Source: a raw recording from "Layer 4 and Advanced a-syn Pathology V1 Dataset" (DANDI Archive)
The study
Alpha-synuclein preformed fibrils, which seed Lewy-like aggregates, were injected into mouse primary visual cortex (V1). Neuronal calcium was then imaged in vivo, in layer 4 at 3-6 months and in another mouse line at an advanced stage of pathology.

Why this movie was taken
It is one of many recordings collected to follow V1 activity after injection, not chosen for its content. It is a spontaneous activity run in live Scnn1a-Cre:GCaMP8s mouse 1001, 3 months after injection; the file does not say whether it received fibrils or was a control. Two-photon imaging shows GCaMP8s, mainly in layer 4 excitatory neurons; it brightens when they fire and does not label aggregates. Left: fluorescence, fixed contrast. Right: same field, dF/F above each pixel's 30th percentile in this clip, 0% black to +83% white; speckle is noise, embossed edges are motion. Recorded at 10 Hz, 4 raw frames averaged per movie frame (0.4 s), so fast events are blurred. The clip is 59.6 s from a run of about 5 min (raw frames 1313-1912 of 3005), resized, smoothed and rigidly aligned; bleaching is uncorrected. Scale unknown; orientation may be rotated or mirrored.

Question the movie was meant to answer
What spontaneous calcium activity, if any, occurs in this field, in which cells, when, and how coordinated is it?

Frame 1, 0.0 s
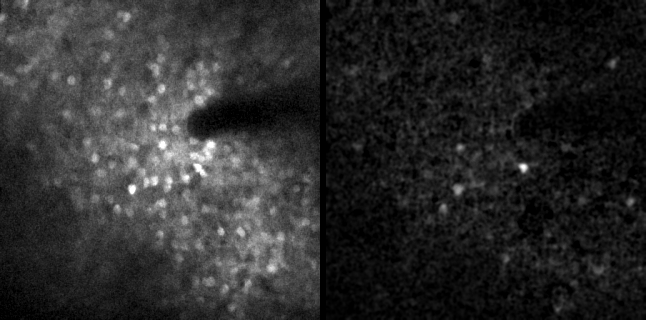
Layer 4 excitatory neurons of V1 are almost all near their resting calcium level here, with only a handful active. Scores of GCaMP8s-expressing somata crowd the field around a dark, blunt-ended gap, probably a blood vessel or the shadow of one.

In healthy cortex these cells are a main target of visual thalamic input, which they amplify through recurrent excitation while local interneurons restrain them, and they pass activity on to layer 2/3. Spikes open voltage-gated calcium channels, and the calcium that enters brightens GCaMP8s. Without a stimulus, firing reflects ongoing thalamic and cortical drive and brain state. The run asks whether that activity stays sparse or gathers into shared events. Seeded alpha-synuclein could alter synapses and excitability, but this mouse's treatment is unknown and aggregates are unlabelled.

At this moment one soma just below the vessel's blunt end shows a strong dF/F rise, and three others nearby, plus a few farther away, are weakly elevated. Some may be decaying from spikes before the clip began. Most equally bright somata show no dF/F signal, so their brightness more likely reflects indicator level or resting calcium than current firing. The neuropil is also quiet, giving no sign of a population-wide event. A single frame cannot show whether the active cells are coordinated.

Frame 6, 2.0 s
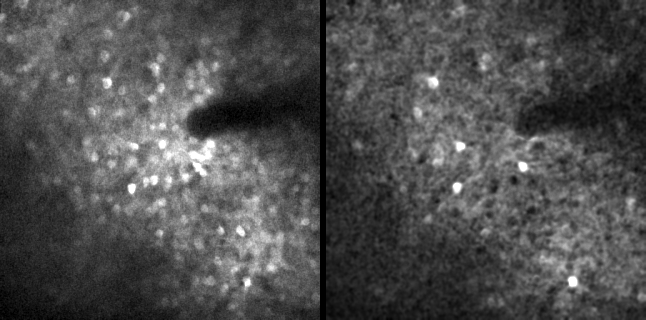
Activity is shifting from isolated firing toward a loosely shared rise. The soma below the vessel's blunt end stays strongly elevated throughout; GCaMP8s fades by half in about 0.2 s in mouse brain (PMC10060165), so this cell is probably still spiking rather than decaying from one earlier burst.

Around it, recruitment is staggered. One soma in the lower field and one to the left of the vessel are already rising at 1.6 s and are strong by 2.0 s. Another on the left, active throughout, jumps at 2.0 s, as do a distant upper-left soma, a cell just below it and a neighbour left of the vessel. The neuropil between them brightens too, while many somata stay flat or look darker than their surroundings. This could be shared thalamic or recurrent input exciting dendrites and axons, with only some cells reaching spike threshold.

The diffuse signal also dips at 1.2 s before climbing to about 30% above its resting level at 2.0 s. Silent somata keep nearly the same contrast through these swings, which argues against a simple brightness flicker, and tissue movement is slight. Neuropil activity is therefore the likelier source, though the discrete somatic rises remain the firmer evidence.

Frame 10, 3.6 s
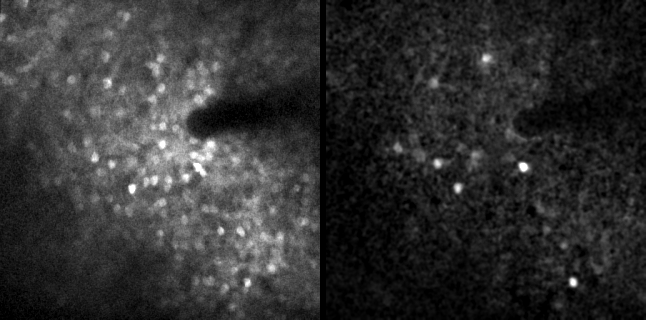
The shared rise is breaking up into a staggered sequence, with layer 4 neurons reaching their peaks at different times rather than bursting together. Left of the vessel, one soma peaks near 2.4 s as its neighbour is still rising; that neighbour peaks at 2.8 s, while the first fades and is almost lost by 3.6 s. A soma just below the upper-left one decays within about a second, as expected once spiking stops and calcium is cleared; the upper-left soma itself falls more slowly and is still raised at 3.6 s. Late on, an upper soma and one at the far left rise modestly.

The soma below the vessel's blunt end and the one in the lower field stay strong throughout, suggesting repeated spiking that outlasts the others.

The neuropil stays about 26-31% above rest until 3.2 s, then falls to about 11% at 3.6 s. Several somata were already declining and silent ones keep their contrast through the step, so waning shared activity in axons and dendrites is a better explanation than a change in overall brightness, though no input was recorded.

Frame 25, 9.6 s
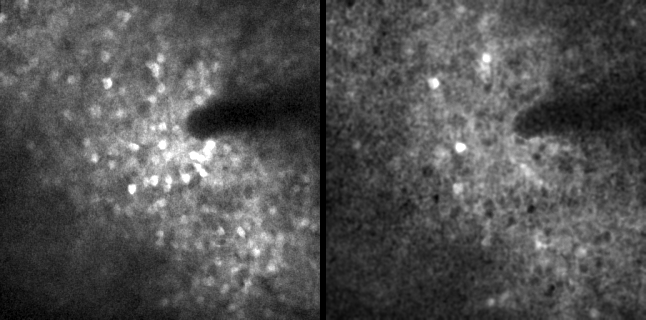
Layer 4 activity passes from one small set of neurons to another, and some cells fire in repeated bouts. The two longest-lasting cells wind down: the lower-field soma fades by 5.6 s, while the one below the vessel's blunt end dims gradually and by 9.6 s is hard to separate from the bright neuropil around it. Spiking probably slowed there, letting calcium be pumped out and buffered.

Meanwhile, a soma left of the vessel rises by 6.4 s, fades by 8.8 s and is strong again at 9.6 s. A lower-field soma also begins near 5.6 s. The upper soma fades and returns by 8.4 s, and the upper-left soma rejoins at 9.6 s. Their overlap could reflect shared thalamic or recurrent input, though chance coincidence remains possible.

The diffuse signal sinks below its usual level at 4.8 s and reaches about a third above it at 9.6 s, when the tissue is almost still. That rise is therefore unlikely to be motion and probably reflects neuropil, which follows local network activity (PMC6664352). Many somata look dark then because they are bright at rest and did not fire, so the same added signal is a smaller fraction of their fluorescence. At 6.4 s, by contrast, a small tissue movement accompanies the brief rise.

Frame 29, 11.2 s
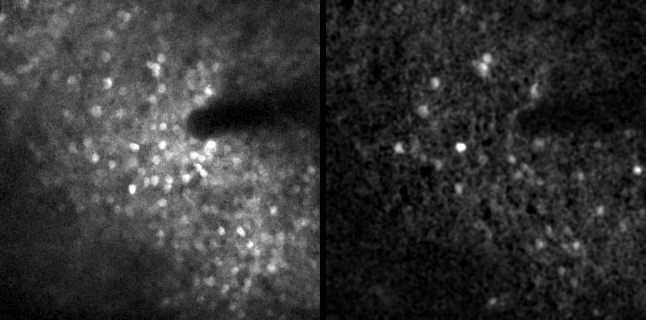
Layer 4 now shows its widest recruitment so far: staggered starts leave about twenty of the eighty most active neurons raised at 10.8 s, against nine at 9.6 s. The soma left of the vessel strengthens through 11.2 s, probably through continued spiking, while the upper-left soma weakens after 10.0 s as its calcium is cleared. Two lower-field somata brighten by 10.4 s and have dimmed by 11.2 s. A far-right soma is faint at 10.4 s but strong at 10.8 and 11.2 s, the clearest new onset, and one on the far left follows the same course.

The starts span more than a second and most labelled cells stay flat, which argues against one synchronous trigger. Common thalamic or recurrent input could still align them loosely; the clustering is close to what chance overlap can produce.

The neuropil peaks about 36% above rest at 10.4 s and is still about 13% above at 11.2 s, while the most active somata persist. Falling activity in axons and dendrites is the likely main cause. The vessel edge also sharpens after 10.4 s, so steadier tissue may help somata look crisper, but it does not account for the large new onsets.

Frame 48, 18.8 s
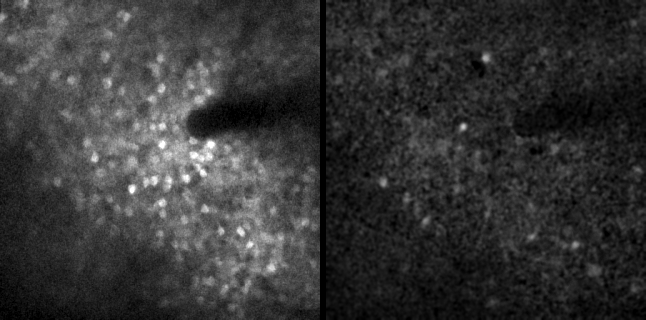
Layer 4 activity returns to a sparse, rotating pattern, and some neurons clearly fire in repeated bouts. The soma left of the vessel weakens by 13.6 s, is barely distinct at 15.2 s, is strong again at 17.6 s and only weak by 18.8 s, when a close neighbour is active instead. A second repeater below it is clear at 13.6 s, weaker at 16.4 s and back at 17.6 s. Their shared return hints at common thalamic or recurrent input, though two cells could coincide by chance.

Other neurons differ in persistence. A far-left soma stays raised from 13.6 to 16.4 s, whereas one in the lower middle jumps at 16.0 s and has faded to about a third by 18.0 s, probably a brief burst. At 13.6 s one soma above the vessel and three below it are active together, the nearest thing to a local group in this stretch. The upper soma fires again near 18.0 s and is still raised at 18.8 s.

The field-wide trough at 12.4 s comes with little movement and unchanged contrast in silent somata, so low neuropil activity is more likely than an imaging dip. The diffuse return at 16.0-18.0 s could be neuropil drive without broad somatic recruitment.

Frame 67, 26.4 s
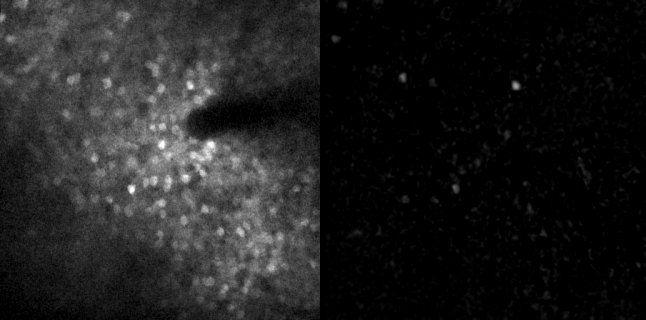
Layer 4 activity remains a relay among scattered neurons, with individual bouts outlasting the field's diffuse swings. A few cells start close together near 20.8 s, one in the lower left most strongly, but they are too few to separate from chance. The soma left of the vessel that was active at 18.8 s weakens at 20.0 and 21.2 s, is strong again at 22.4 s and has gone by 24.0 s, making it another repeater. A soma near the upper-left corner is clear from 22.4 s and weaker by 26.4 s. The upper-left soma that fired at 9.6 s is active again from 22.0 to 25.2 s with dips between, so it too fires in bouts. As it fades, a neighbour further left becomes stronger.

The clearest new onset is a soma just above the vessel's tip: absent at 24.0 s, strong at 25.2 s and still strong at 26.4 s. Several other somata are also raised at 25.2 s, possibly through common thalamic or recurrent input. Tissue movement is among the largest of the clip at that moment, so the simultaneous diffuse rise is less secure. At 24.0 and 26.4 s almost no somata stand out even against the dim surround, so these are real lulls in detectable firing.

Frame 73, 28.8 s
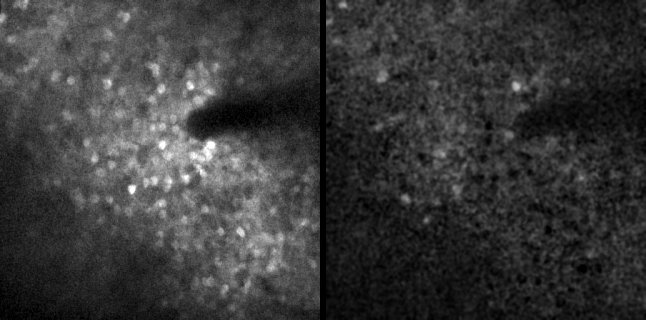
Layer 4 activity is still passing between individual neurons rather than gathering into a burst. At the upper left, the soma active at 26.4 s weakens at 26.8 s, just as a neighbour to its right, itself active until 25.2 s, fires again, peaks at 27.2 s and decays by 28.4 s. That is probably another short spike burst followed by calcium clearance. A third soma, further left, is newly active at 28.4 and 28.8 s. Such close handovers suggest neighbours need not fire together, though they do not show that one cell drives the next.

The soma above the vessel's tip fades through 27.6 s and is brighter again by 28.8 s, perhaps from renewed spiking. A spot left of and below the tip brightens mainly at 28.0 s.

The diffuse signal is near its lowest as the neighbour peaks, so that burst owes nothing to background. It then climbs at 28.0 s and again by 28.8 s without broad somatic recruitment, probably because neuropil input is rising. The late somatic rises stand out from their surroundings, so the diffuse change does not create them.

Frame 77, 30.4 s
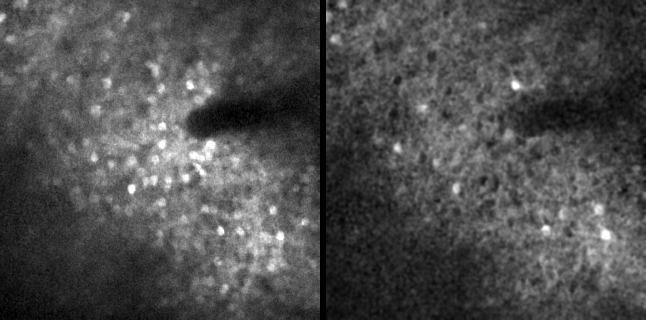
Layer 4 activity first continues as a relay near the vessel, then at least three lower-right somata brighten together, an abrupt group onset. The soma above the vessel's tip strengthens through 29.6-30.0 s and stays strong, supporting renewed spiking. A soma at the tip's lower edge and another farther down and left also rise from 29.2 s and are strong by 29.6-30.0 s. The first then fades sharply while the other persists more clearly, so their overlapping bouts end differently. The upper-left soma active at 28.8 s has already faded by 29.2 s.

The lower-right group appears within one 0.4 s step at 30.4 s, each member rising by about half of its resting brightness, along with a soma far away on the left. Such large, separate jumps are best explained by spiking, and shared thalamic or recurrent input could recruit these distant cells together.

The diffuse signal had already been building since 28.8 s, to about 30% above rest, so neuropil activity leads the group. Tissue movement is small at the onset and the vessel edge does not change, so a focus shift is an unlikely source of these cells.

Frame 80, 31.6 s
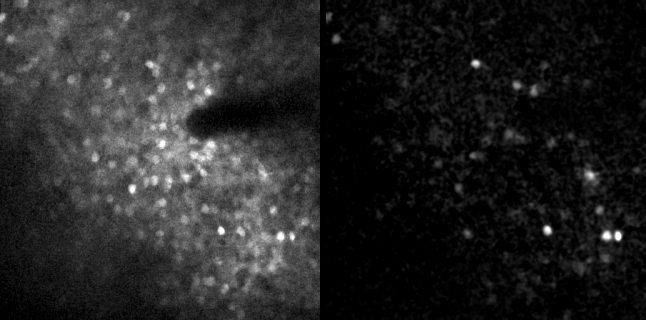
Layer 4 neurons now join a coordinated event that reaches well beyond the lower right. The lower-right soma strongest at 30.4 s stays strong, and its immediate neighbour joins it 0.4 s later and soon exceeds it; both still stand out at 31.6 s. A third, farther left, holds its level at 30.8 s and strengthens from 31.2 s, while another just above peaks near 30.8 s and fades. A further soma higher on the right becomes strong only at 31.2 s. A soma well above the vessel appears at 30.8 s and persists, and a neighbour joins the cell above the tip.

About a dozen neurons start within 1.2 s around 30.4-30.8 s, more than random timing of the same bouts would usually give. Starts are as common in the upper field as in the lower right, so the event is distributed rather than one local patch. Staggered recruitment fits shared thalamic or recurrent input reaching cells with different thresholds better than one synchronous trigger.

Diffuse dF/F collapses at 31.6 s while the strongest somata persist, so their signals do not depend on the background. The collapse probably reflects shared neuropil activity ending before somatic calcium is cleared.

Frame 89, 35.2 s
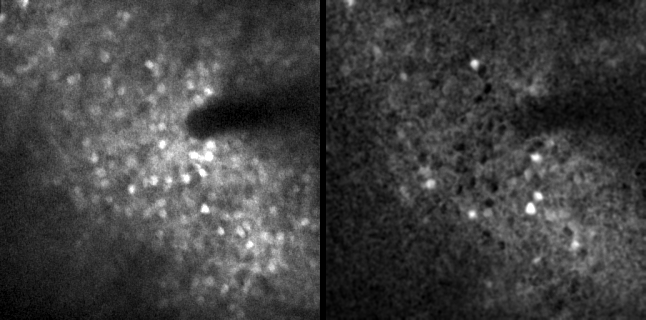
The coordinated group ends as its neurons quieten over similar times, and a different set of layer 4 cells takes over. The adjacent lower-right pair decays nearly in parallel and is weak by 33.6 s. Its signals take about a second to halve, longer than GCaMP8s itself needs (about 0.2 s; PMC10060165), so firing probably tapered rather than stopping at once. The soma to its left fades a little later, and the one higher on the right also dims, but the soma well above the vessel stays raised.

Recruitment then moves toward the vessel. A soma up and left of the old group is faint at 33.2-33.6 s, strong from 34.0 s and still strong at 35.2 s, so it probably keeps spiking. A left-sided soma also rises at 33.6 s and persists, while an upper-left one is active at 34.0-34.4 s and then fades.

By 34.8-35.2 s a soma below the vessel, a close neighbour of the persistent cell and one in the lower left are strong too, possibly through shared input. The neuropil rises over the same steps. Silent somata look dark within it because they do not take part; the accompanying movement is slight, so it is unlikely to have made this joint increase.

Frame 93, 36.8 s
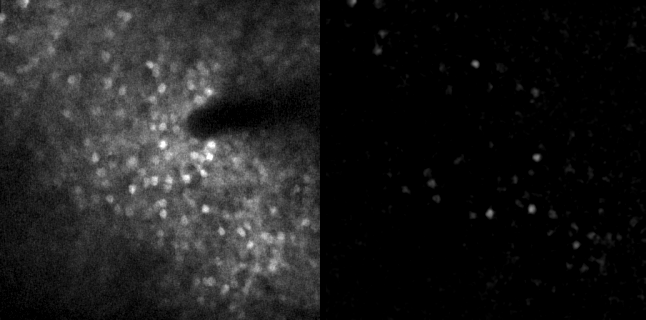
Layer 4 neurons near the vessel break from joint activity into separate decays and new onsets. The two adjacent somata that were strong at 35.2 s part ways: one is only a trace by 36.4 s, probably after a brief burst, while the other dims at 36.0 s yet stays distinct through 36.8 s. The soma below the vessel also persists. Because these signals diverge and outlast the diffuse rise, they are best read as separate bouts of firing.

Meanwhile, a soma to the lower right joins at 35.6 s and fades by 36.4 s, and another beyond it peaks at 36.0 s. A soma left of the pair strengthens at 36.4 s as its own neighbour weakens, and an upper-left cell flares mainly at 36.0 s. About fifteen of the eighty most active cells are raised at 36.0 s, but their starts are spread out. Shared input could bias this staggered recruitment, yet no common trigger is evident.

Diffuse dF/F falls over several steps to near zero by 36.8 s, probably as neuropil activity wanes. Several somata decline relative to their surroundings as well, so their decay is not simply the dimming field.

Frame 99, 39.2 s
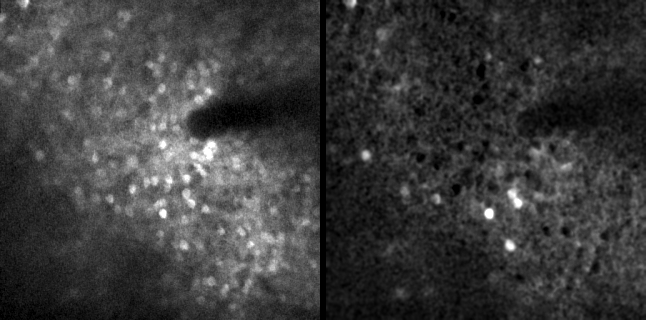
Layer 4 activity first winds down, then a small group of neurons below the vessel lights up almost together. The upper-left soma peaks at 37.2-37.6 s and is weaker by 38.0 s, as expected when calcium is cleared after a short burst. The soma below the vessel's tip and the one farther down and left also fade, while neuropil falls to its lowest level of the clip.

By 38.8 s that lower-left soma is very strong again, probably from renewed spiking. A soma below and right of it rises in the same step, as an adjacent pair starts to brighten; all are strong by 39.2 s. A far-left soma leads them slightly, already raised at 38.4 s, and a cell above the vessel rises late, so the group is not confined to one patch.

Shared thalamic or recurrent input could recruit these cells, perhaps with a change in arousal or movement. The number of starts is close to the limit expected by chance. Neuropil builds up over three successive steps from 38.4 s alongside the cells, and sideways movement is small. The vessel edge blurs at 39.2 s, so some motion is present, but the large, selective rises of a few somata are difficult to explain that way.

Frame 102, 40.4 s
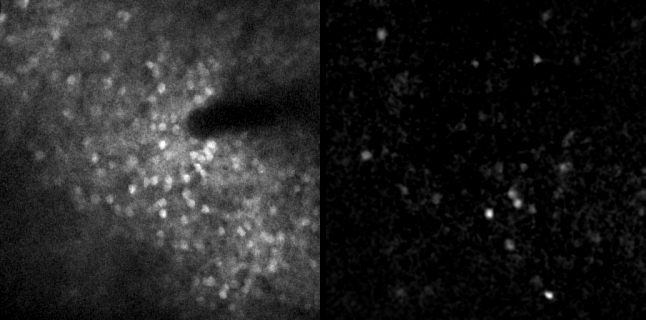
The group of layer 4 neurons below the vessel winds down cell by cell. The adjacent pair is strongest at 39.6 s, then both members fall to about 60% of their peak by 40.4 s. The soma below and right of the pair peaks earlier, at 39.2 s, and weakens from then on, while the lower-left one stays strongest, probably through further spiking. These unequal courses fit calcium clearance after bursts of different length.

Recruitment has already moved outward: a soma near the bottom edge is rising at 39.6 s and strong from 40.0 s, while the upper-left soma brightens at 40.0 s as the neuropil dims, so the background cannot explain its rise. A cell above the vessel also keeps strengthening. Common thalamic or recurrent input may have briefly aligned the group, but these later onsets make it a spreading, loosely timed event rather than a single field-wide burst.

Diffuse dF/F peaks at 39.6 s and is nearly gone by 40.4 s. Neuropil activity thus probably ends before the somata have cleared their calcium; the pair and the soma below it also fall relative to their surroundings, so their decay is real.

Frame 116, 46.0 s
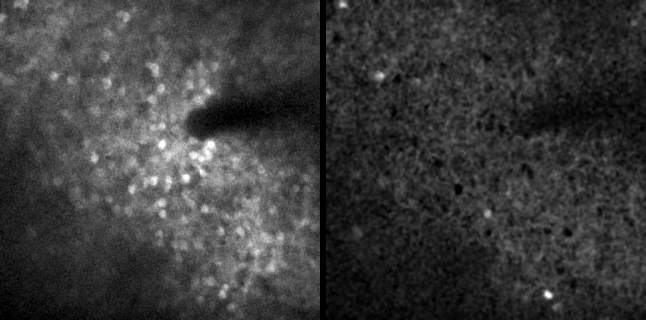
The group of layer 4 neurons below the vessel winds down slowly to one persistent member, and activity then reappears elsewhere. The lower member of the adjacent pair dips at 40.8 s but recovers and stays clear through 42.8 s, so it probably fired again; the soma below and right of it is still visible at 42.4 s. Both fade from 43.2 s and are lost by 45.2 s, as spiking stops and calcium is cleared. The lower-left soma strengthens again to 42.4 s and remains distinct, though weaker, at 46.0 s, so it probably keeps spiking at a lower rate.

The upper-left and far-left somata weaken by 44.0 s, and a cell above the vessel peaks at 42.4 s before fading. Few somata stand out from their surroundings at 44.4 s, a true lull. The bottom-edge soma declines steadily to about a quarter of its resting brightness above baseline at 45.2 s, then is strong again at 46.0 s, adding another repeater. An upper-left soma, below the earlier one, and one at the corner are also raised then.

Shared input could align these distant cells. Diffuse dF/F rises in the same step with only slight movement, so neuropil drive is plausible.

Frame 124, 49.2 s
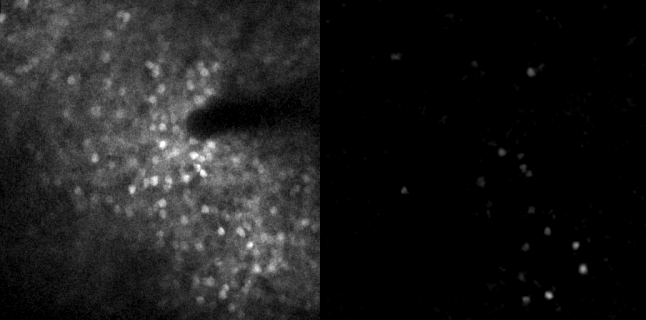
Layer 4 neurons from below the vessel to the lower right, with a few above it, now fire in overlapping bouts, one of the clip's strongest coordinated events. At 47.6 s one lower-right soma brightens within a local haze as several others begin to rise. Its lower neighbour is rising then and near its strongest at 48.0 s, when a soma above the vessel's tip and more cells below it are also strong. About a dozen starts fall within 1.2 s, more than random timing would usually give. This near-joint onset fits shared thalamic or recurrent input, perhaps with a change in arousal.

The neuropil brightens most along the same band, by about 40% in the lower right against roughly 20-30% elsewhere, which suggests local synaptic and axonal activity. Crescent-shaped somata show that the tissue moved by a small fraction of a cell's width, which may exaggerate single cells at the onset but not the regional rise.

By 49.2 s diffuse dF/F has collapsed, yet about ten somata remain distinct, the lower-right ones most strongly. Their persistence favours real firing, with calcium now clearing. The bottom-edge soma was active beforehand and stays active, so the event did not start it.

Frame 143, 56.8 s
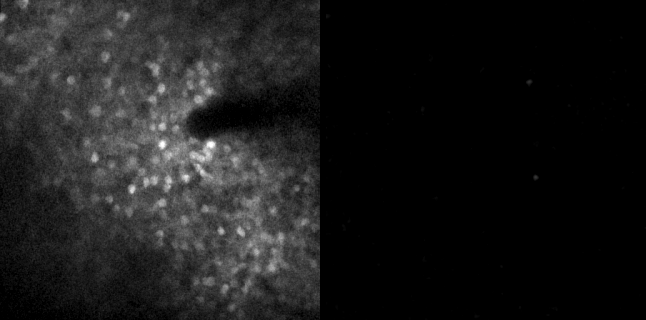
The coordinated event fades with a brief second flare, and the network then falls into its quietest stretch. At 50.0-50.4 s diffuse dF/F jumps back and several neurons brighten again: the soma above the vessel's tip, the bottom-edge soma, one left of the vessel and one at the upper left. The lower-right somata recover little. This may be a weaker return of shared input. The bottom-edge soma then sinks to a faint signal by 52.4 s, and the lower-right members are weak or gone by 52.8 s. The cells stay quiet when diffuse dF/F returns at 54.8 s, so most of the decline is probably real calcium clearance after spiking stopped.

From 52.8 to 54.0 s almost no soma stands out even against the dim surround, so detectable firing has nearly ceased, although single spikes could be missed.

Other cells then take over. A soma left of the vessel is visible from 52.4 s and persists, weakly, to 55.6 s, when one below the vessel is strongest and another near the tip's lower edge is raised. By 56.8 s only the one below the vessel and a weak one above the tip remain distinct.

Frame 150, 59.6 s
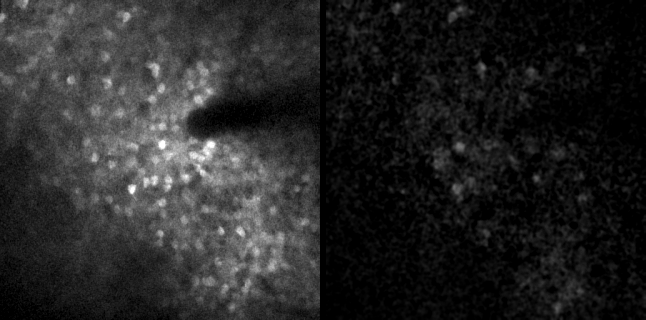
Layer 4 activity ends the clip with a few neurons firing in overlapping bouts. The soma left of the vessel that was active until 55.6 s fires again from 56.8 s, peaks at 57.2-57.6 s and is nearly lost by 58.8 s, probably a short burst followed by calcium clearance. Another, left of and slightly below the tip, emerges by 57.2-57.6 s and stays distinct to 59.6 s, so it probably keeps spiking. The soma below the vessel nearly vanishes at 57.2 s, returns by 58.0 s and persists.

The diffuse signal jumps by about a fifth at 57.6 s and is mostly gone by 58.4 s. The tissue shifts in the same step, but only by a small fraction of a cell's width, so a brief neuropil event probably contributes. At 59.6 s a patchier haze appears below left of the vessel and at the lower right, with several somata raised, among them a bright lower-left soma that had been quiet since about 34 s. It could be neuropil input starting another shared bout, but the clip ends before that can be tested.

Overall, this minute shows sparse, rotating firing punctuated by a few loosely timed events shared across the field. Without knowing the treatment, that pattern cannot be linked to alpha-synuclein.

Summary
Layer 4 excitatory neurons in V1 normally amplify thalamic input through recurrent excitation, restrained by local interneurons. Their spikes admit calcium, which GCaMP8s reports. Here activity was mostly sparse, passing among scattered cells in bouts from about a second to several seconds, with a few moments when many cells joined in.

From 0 to about 9 s, one soma below the vessel stayed active for several seconds while others took turns. Some cells fired repeatedly, notably one left of the vessel (2.4, 6.4, 9.6-11.2 and 17.6 s) and one at the upper left (2.4, 10, 22, 25.2 and 27.2 s). Wider events came at 9.6-11 s, 30.4-33 s, 38.8-43 s and 47.6-50.4 s. Each recruited cells over several frames and ended unevenly, as expected if calcium cleared after bursts of different length. The quietest stretch followed, near 53-54 s. Diffuse swings of up to about a third accompanied the events. Silent somata kept nearly the same contrast through them and sideways movement stayed small, so they probably reflect neuropil, which follows local network activity (PMC6664352). Some motion did accompany them, focus changes in depth were not measured, and no input was recorded.

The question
The movie answers this largely. Spontaneous activity clearly occurs: discrete somata brighten while most stay flat, as at 0.0, 11.2 and 31.6 s. The active cells change continually, although some return. At the widest moments, 10.8, 31.2 and 48.0 s, about a fifth to a quarter of the eighty most active somata were raised together; at 53-54 s none were. Starts near 30.4 s clustered more than chance allows; the cluster near 47.6 s did so among the most active cells but not in a broader set of somata. Those at 9.6 and 38.8 s were borderline. At 30.4 s the recruited cells were spread over the upper field and lower right, so coordination is distributed and loosely timed, not one local patch or a synchronous burst. Averaging to 0.4 s hides spike order. Treatment is unknown and aggregates are unlabelled, so no link to alpha-synuclein can be drawn.

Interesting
1. Touching somata were sometimes active together: a lower-right pair at 31.6 s, whose members started 0.4 s apart, and a pair below the vessel at 39.2-40.4 s. Activity was slightly more alike in cells a few cell widths apart than in distant ones. They may share input. I am fairly sure they were co-active, but unsure why; signal spread could contribute to the second pair. Faster imaging with neuropil subtraction across the full run would test this.

2. The diffuse swings were about two to three times larger here than in four other recordings from this dataset, one of them a spontaneous run in the same mouse, and starts did not cluster clearly beyond chance in those. A fluctuating brain state or stronger shared input could explain this. In darkness, running barely drives excitatory cells in layers 2/3 and 4 of V1 (PMC5030095), so running alone may not suffice; the lighting here is unknown. Confidence in the difference is moderate, in its cause low. Tracking running and pupil size, with imaging of thalamic axons, would help.

3. One of the brightest somata, lower left of the vessel, was among the most persistently active cells until about 33 s, exceeding 80% dF/F near 2.4 s and 60% near 30 s, then stayed almost silent until 59.6 s. Other bright somata showed no such change. Its input or excitability may have switched. The observation is fairly secure, the cause unknown. Targeted recording, then aggregate staining, could test it.

